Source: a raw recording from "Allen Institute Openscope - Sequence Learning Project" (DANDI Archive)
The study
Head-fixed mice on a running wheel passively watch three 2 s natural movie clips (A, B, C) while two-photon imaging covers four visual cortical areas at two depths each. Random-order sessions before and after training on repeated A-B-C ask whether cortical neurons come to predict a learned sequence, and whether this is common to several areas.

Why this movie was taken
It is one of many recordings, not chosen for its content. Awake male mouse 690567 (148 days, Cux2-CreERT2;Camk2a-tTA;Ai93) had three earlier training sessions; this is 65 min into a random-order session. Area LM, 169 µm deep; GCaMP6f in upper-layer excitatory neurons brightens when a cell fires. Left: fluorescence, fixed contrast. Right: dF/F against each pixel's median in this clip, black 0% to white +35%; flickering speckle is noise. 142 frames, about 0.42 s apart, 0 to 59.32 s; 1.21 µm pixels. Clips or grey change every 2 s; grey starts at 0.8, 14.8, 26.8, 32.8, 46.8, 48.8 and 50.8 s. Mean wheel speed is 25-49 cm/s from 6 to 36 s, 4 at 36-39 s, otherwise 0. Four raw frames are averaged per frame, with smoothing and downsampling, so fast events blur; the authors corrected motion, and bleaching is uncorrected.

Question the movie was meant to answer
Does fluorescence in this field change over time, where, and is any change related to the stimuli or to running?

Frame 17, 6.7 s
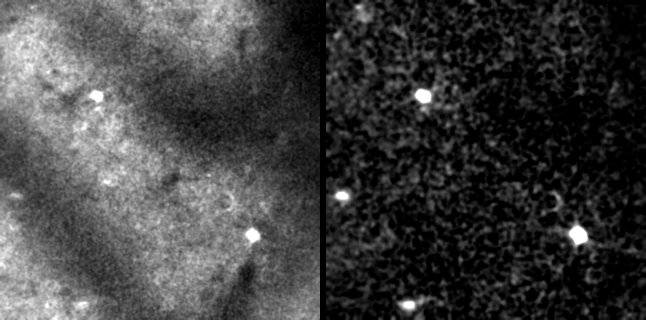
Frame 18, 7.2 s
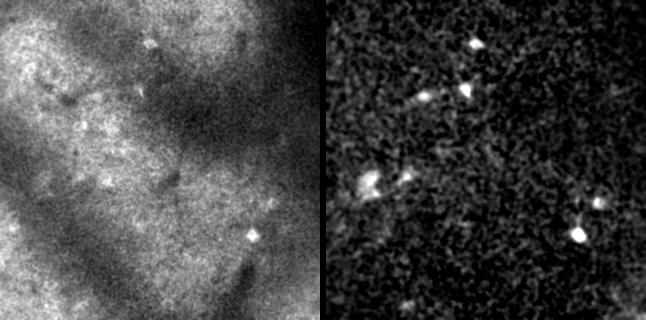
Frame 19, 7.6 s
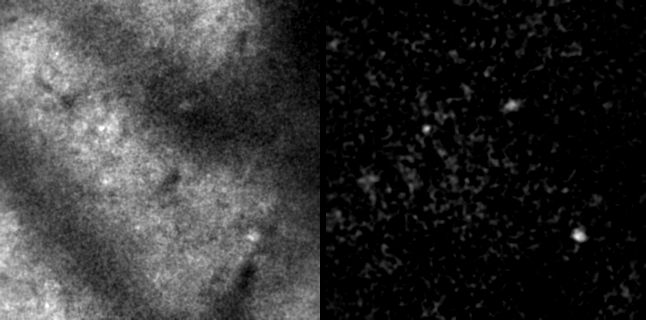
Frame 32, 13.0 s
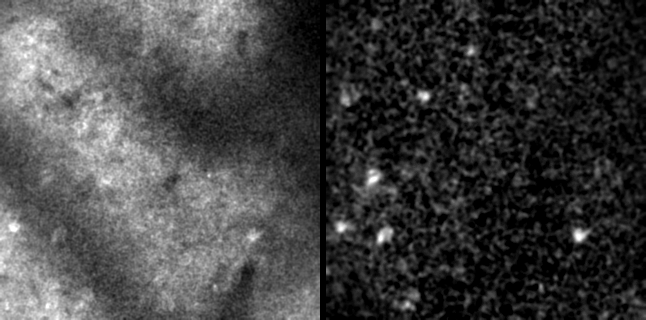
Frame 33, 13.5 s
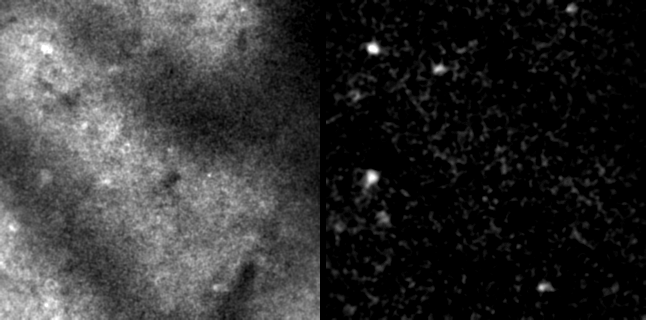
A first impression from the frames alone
The late clip-C cells may depend on what was shown before C. Seen: the set is strong at 6.7, 12.6, 26.5-26.9 and 32.8 s, in C presentations that followed clip A or B. It is weak at 18.5-18.9 s, when C followed grey, and absent in the next C, which followed C. The mouse ran throughout, so wheel state does not separate strong from weak cases. Inference: response to the same late scene may be scaled by clip history, through adaptation, context or expectation. Bouts at 1.7-2.0 s into C also leave open anticipation of the clip's end. Alternatives: a few seconds of low responsiveness around 18-22 s, eye position, or chance, with only four strong against two weak cases.

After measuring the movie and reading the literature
Late-clip firing varies; preceding clip not the rule
A few visual-cortex cells fire near the end of one film clip on some showings and not others; the preceding clip seemed to explain this in one minute of recording, but the one cell that could be tested properly eight days earlier did not follow that rule.

The decisive test, many running- and pupil-matched repeats of clip C, cannot be run on these one-minute excerpts. What follows tests only whether a fixed dependence on the preceding item holds.

A few excitatory cells in mouse LM fire about 1.7-2 s into clip C. The first reader noticed that they fired when C followed A or B and hardly when it followed grey or C. That is in the pixels: in the order A, A, grey, C, B, B, the lower-right soma rises by 73, 58, 9, 2, 55 and 16%, and an unsmoothed measurement agrees. The image stays still and in focus.

The rule is less tidy than described. Five cells had repeated late-C events; all five lean the stated way on average, but only 2 of 5 obey it in every trial, and one B-preceded trial had as few events as the grey-preceded one (2 each). The population split ranks first or second of 15, which is suggestive at best because it was chosen afterwards. One named site is mainly a B cell. Both weak trials coincide with the slowest running.

An earlier movie of the same field, before training, supplies an independent check of one cell. The field registers at 0.92 and the soma lights up. Its events again occur only in late C (0 of 132 time shifts match), so its preferred moment is stable. Its amplitude does not follow the rule: 19 and 35% after grey, 27% after C, 8 and 53% after B, 12% after A. This is one cell at rest, so a rule that needs training or running survives.

Some results point the other way. Late cells fail together, more orderly than independent noise. In that earlier movie an early-C cell was largest on both grey-preceded trials, although in the main movie it answered well after A, C, grey and one B. Of the other five movies, two run against the claimed direction and three weakly along it, often on a single cell; pooled tests are null.

My reading, inferred at about 75%, is stable timing with variable gain, shared between cells through state or gaze. The cause is untested. Frame averaging cannot abolish a 70% response, but picking one minute from a long session can produce such a split by chance. The nearest published result is timed episodes with unstable gain in V1 (PMC8397750); behavioural state is known to alter repeat similarity (PMC9481246). Little is left as new. The record reports no such analysis.

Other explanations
(1) Preceding item (adaptation or context), about 17%, of which learned expectation about 4%. For: post hoc late split, 1st or 2nd of 15; 5 of 5 repeat late cells lean that way on average. Against: 2 of 5 obey it in every trial; the lower-right cell breaks it earlier; about 3 B-driven cells respond after A (ratio 1.14) and after grey (1.08, 0.87) alike while running. For learned expectation specifically: the trained B-C pair is mixed and the untrained A-C pair is strongest.
(2) Running or arousal dip at 18-21 s, a candidate source inside the best explanation, untested. For: slowest running bin; late responses absent in 3 of 3 stationary C trials here. Against: early-C cell 42-44% at 19.4 s in that bin; the soma fired at rest earlier.
(3) Eye position, also inside the best explanation: not testable.
(4) Motion, defocus, bleaching, saturation, under 2%: shifts 0.1 px or less, image correlation 0.80-0.81 in weak trials versus 0.76-0.81, at most 0.24% saturated pixels, strong responses before and after.
(5) Processing. Frame averaging (0.42 s) can roughly alter a brief peak, not turn 73% into 2%; smoothing excluded (unsmoothed ROI); median baseline cannot act on single trials. Excerpting one minute of about 67 can create the apparent rule by chance and is the main concern.
(6) Clip-end anticipation or offset response: the soma is silent at the ends of A, B and grey; 0.42 s frames cannot exclude a C-offset component.

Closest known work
Nearest: PMC8397750 (opened, passages): mouse V1 layer 2/3 responses to repeated movie clips are precisely timed sparse episodes with unstable gain, also variable between trials. Same: fixed moment, variable amplitude, over days. Differs: V1, emphasis on weeks, not sorted by preceding clip. Left as new: only the LM instance and the untested history split.
PMC9481246 (opened, passages): similarity of population responses across repeats falls when pupil or running changes; supports the state account; Neuropixels, mainly V1.
PMC8967903 (opened, passages): running modulates cells in six areas including LM with both signs.
PMC10849505 (opened, passages): trained ABCD sequences in V1 L2/3; no significant substitution error, omission-related activity; same element decodable by context, possibly slow drift.
PMC12803279 (opened, passages): adaptation and global context effects in V1 oddballs; shows history effects exist in general.
PMC8295255 (opened, passages): response timescales and adaptation to movies across V1, LM and beyond; passages read do not sort one clip by the preceding clip.

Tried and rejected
Global silence at 18-22 s: rejected for early C (9 active cells at 17.7 s, 5 at 19.4 s), though late phases are quiet. Motion, defocus: rejected. Next-item account: C followed by A is strong at 6.8 and 12.8 s but absent at 20.8 s. Pooled suppression after grey or the same clip: not found, p=0.52 including the main movie. Re-identifying other late cells 8 days earlier was uninformative: upper-middle one 13% event and left-edge one 15% event, both late C after grey, upper-left none; (180,44) had no late-C event and its local match was poorer (0.82).

